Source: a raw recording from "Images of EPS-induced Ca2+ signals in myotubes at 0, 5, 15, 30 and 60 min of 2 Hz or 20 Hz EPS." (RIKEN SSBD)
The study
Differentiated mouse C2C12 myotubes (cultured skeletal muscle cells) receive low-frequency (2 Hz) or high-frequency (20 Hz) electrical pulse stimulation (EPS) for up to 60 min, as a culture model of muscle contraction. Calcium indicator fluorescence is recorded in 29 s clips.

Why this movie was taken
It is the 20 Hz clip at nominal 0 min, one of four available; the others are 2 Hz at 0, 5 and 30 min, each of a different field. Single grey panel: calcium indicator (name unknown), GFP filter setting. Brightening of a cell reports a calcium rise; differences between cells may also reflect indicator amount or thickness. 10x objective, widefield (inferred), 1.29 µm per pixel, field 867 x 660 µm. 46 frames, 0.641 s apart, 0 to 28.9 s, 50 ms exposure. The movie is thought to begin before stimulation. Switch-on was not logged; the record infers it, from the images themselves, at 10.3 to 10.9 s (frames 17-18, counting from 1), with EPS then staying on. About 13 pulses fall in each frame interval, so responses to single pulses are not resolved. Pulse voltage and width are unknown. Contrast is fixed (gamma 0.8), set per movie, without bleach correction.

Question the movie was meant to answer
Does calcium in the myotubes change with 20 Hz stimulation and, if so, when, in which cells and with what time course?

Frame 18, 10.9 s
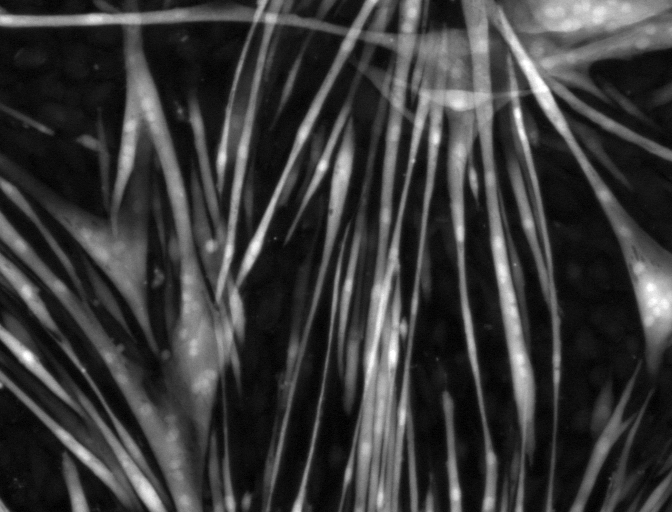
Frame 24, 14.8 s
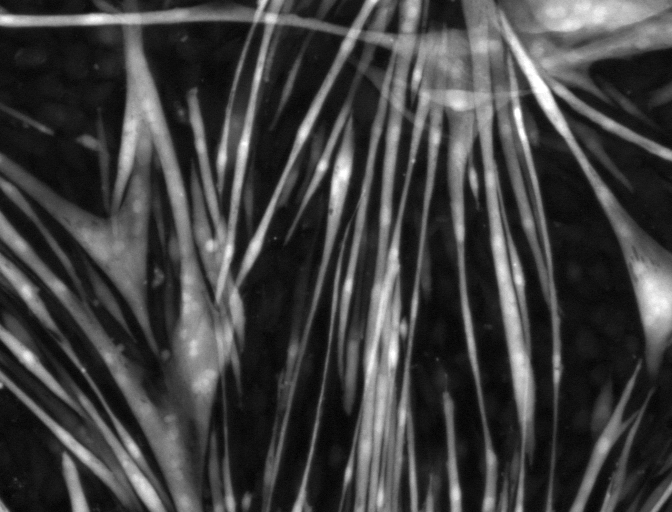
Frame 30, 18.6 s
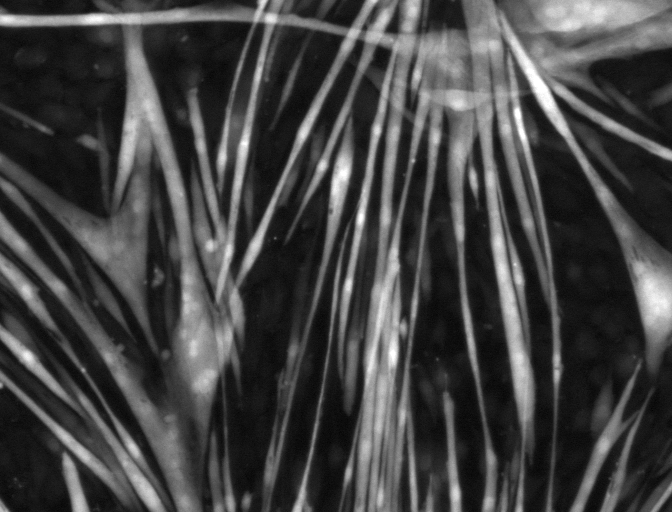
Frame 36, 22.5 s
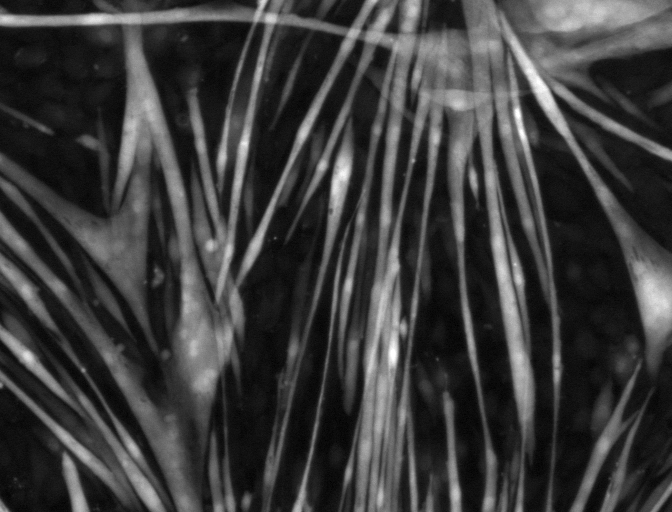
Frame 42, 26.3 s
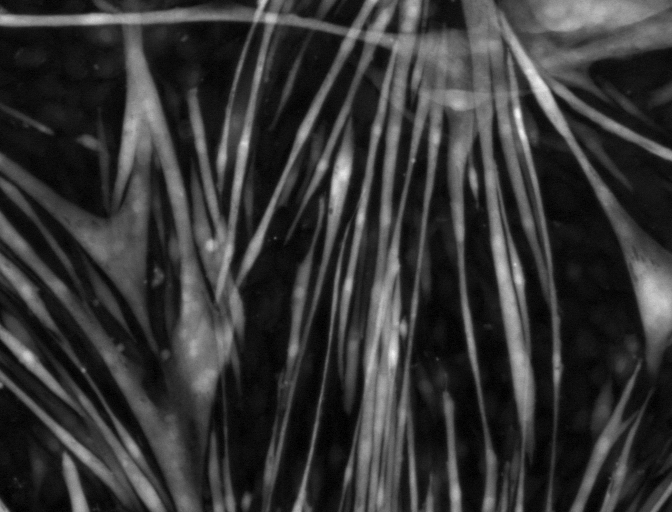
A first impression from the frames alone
Frame-to-frame alternation may mean the tube follows every second pulse (10 Hz) and is not unfused 20 Hz ripple. Seen (measured in the notes): one tube alternates by nearly a tenth between successive frames late in the clip. Established: a 50 ms exposure equals one 20 Hz period, so integration should largely cancel any steady one-to-one ripple. Inference: at 0.641 s per frame, a 10 Hz rhythm advances about 6.4 cycles and would nearly alternate, whereas 20 Hz advances about 12.8 cycles and would not. Two-to-one capture (refractory membrane or calcium alternans) therefore fits better than the incomplete fusion at 20 Hz suggested earlier. It could also explain the half-level steps in late recruits.

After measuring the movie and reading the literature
One muscle tube may answer alternate pulses unequally
During electrical pulses at 20 per second, one cultured muscle tube in one movie gradually began flickering bright-dim in alternate video frames while its neighbours stayed steady; timing taken from the sister movies suggests, but does not prove, that odd and even pulses were raising its calcium unequally.

The key test cannot be run here: nothing records when the 20 Hz pulses fell, and the reader's own prediction, a 2.4-frame rhythm, came out wrong. What follows concerns one tube in one movie.

When pulses begin, most myotubes jump to a bright calcium plateau. One tube at the left edge behaves differently from its neighbours. From about frame 27 it is brighter in odd frames and dimmer in even ones, growing to about +/-4% by the end. This survives in unprocessed data, where 18 of 19 frames keep the pattern. It is absent before stimulation and in neighbours, covers the tube's width and involves almost no movement. A field-wide search at all frequencies finds no other sustained rhythm late in the clip. Whole-frame flicker in the movie is not the cause.

The reader proposed that the tube follows every second pulse. The observed rhythm is 0.48-0.50 cycles per frame, not the predicted 0.41. The prediction assumed nominal timing, and the 2 Hz sister movies contain a clock: their pulse-locked signal aliases to 0.300-0.301 rather than 0.282 in all three, meaning about 1.30 pulses per frame. Assuming that ratio holds at 20 Hz, each frame spans 13.0 pulses. One response per pulse would then be frozen and invisible, while a difference between odd and even pulses would appear as nearly perfect alternation. The idea thus survives with a corrected argument. It also follows that a smooth trace in other tubes says nothing about whether their responses are fused.

The mechanism is untested. Complete loss of every second response should lower the mean and ripple fully at once; here the mean rises and the alternation grows, more like graded calcium alternans. Dye saturation, unknown strobe phase and noisier raw ratios before frame 27 limit this.

Against a pulse-locked reading, another tube shows brief rhythmic dips at a slower rate, so a free oscillation that happens to match half the frame rate remains possible, at about one in five. The suggestion that half-level and late tubes are also two-to-one is not supported; most stretches are too short to test.

The record does not mention alternation, and the probable source paper could not be opened. The nearest results read are atrial calcium alternans and calcium summation in C2C12 up to 5 Hz. A possible case in a skeletal myotube is what remains new. Imaging at 200 frames/s with logged pulses would settle it; a small change of frame interval would move the alias predictably if the rhythm is pulse-locked.

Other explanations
1. Endogenous oscillation near 0.77 Hz (or a higher alias), by chance near half the frame rate. For: would look identical; another tube (about x=365, y=170) shows brief rhythmic dips at 0.235 cycles/frame in frames 19-32, R2 0.88. Against: must lie within about 0.02 cycles/frame of 0.5; coherent for 20 frames; absent before EPS and in 2 Hz movies; no other sustained narrow-band cluster at any frequency in frames 27-46. About 20%.
2. Clock mismatch or longer subharmonic at 20 Hz. For: calibration was made at 2 Hz only; a 26-pulse rhythm also aliases to 0.5 (arithmetic). Against: needs a coincidence or a very long lock. About 8%.
3. Unfused 1:1 ripple. Against: alias 0.18 at nominal timing (R2 about 0.006) or about 0.01 calibrated. About 2%.
4. Motion or focus. For: centroid shifts in step, about 0.05 px. Against: too small; whole width brightens. About 3%.
5. Imaging, compression or normalisation artefact. For: whole-field flicker exists. Against: present in raw 8-bit ratios, 18 of 19 frames; neighbours and pre-stimulus frames lack it. About 2%.
Separate question, growth: a constant 2:1 response with slow strobe beat fits nearly as well (AICc -6.0 versus -10.6 for onset ramp), but predicts reversed alternation of up to 1.6 units at frame 20 (0.1 to 1.2 in frames 22-24), where frames 22-26 are within 0.1. Raw ratios are noisier there (+/-0.6%), so growth is only moderately supported.

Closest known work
Nearest phenomenon: PMC9855423 (opened passages): rabbit atrial cells paced at 1.6-2.5 Hz show alternating large and small calcium transients, with release refractoriness discussed as a contributor. Same: period doubling under fast regular pacing. Differs: heart cells, resolved transients, pacing raised stepwise.
Nearest system: PMC5593883 (opened passages): C2C12 driven optically at 1, 3 and 5 Hz shows calcium summation to a 'rough tetanus'. Differs: only to 5 Hz; no alternation in passages read.
PMC3534077 (opened passages): C2C12 with Fluo-8 at 1 Hz follows the pulses; no 20 Hz data in passages read.
PMC5760720 (opened passages): 1 Hz twitch and 20 Hz tetanic calcium responses in human stem-cell myotubes; no alternation in passages read.
PMC13394671 (opened passages): review of C2C12 EPS settings.
PMC7522805: probable source, could not be opened.
Left as new: a possible 2:1 calcium pattern in one skeletal myotube at 20 Hz. Ten searches found no such report, but they cover only titles and abstracts of open papers.

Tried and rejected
- Predicted 2.4-frame alias: R2 0.03.
- Extension to half-level tubes and sheet: no significant alternation in the one half-level tube with a usable run (0.91 +/- 0.66%) or the sheet (-0.06 +/- 0.39%); other half-level stretches last only 3-5 frames, too short to test.
- A second alternating tube (x=553): early episode best fits 0.43, then irregular; not counted.
- Rhythm in frames 19-32: the 0.235 dips near x=365 do not persist as a narrow band in frames 27-46; most other early clusters sit at the low-frequency edge (0.14) and look like onset curvature.
- 2:1 in 2 Hz movies: 0.35 and 0.15 have median R2 0.005-0.022, versus 0.39-0.56 for the pulse alias. The apparent 0.49 peak in the 30 min movie is a second harmonic folding onto slow drift (inferred).
- Half-clip estimates of the 2 Hz alias scatter: 0.294-0.295 in the 0 min movie, 0.300-0.301 in the others; all are nearer 0.300 than 0.282.
- Failed scripts: memory error (redone in 11); segmentation step of a check failed after the raw-ratio test and was replaced by a check.

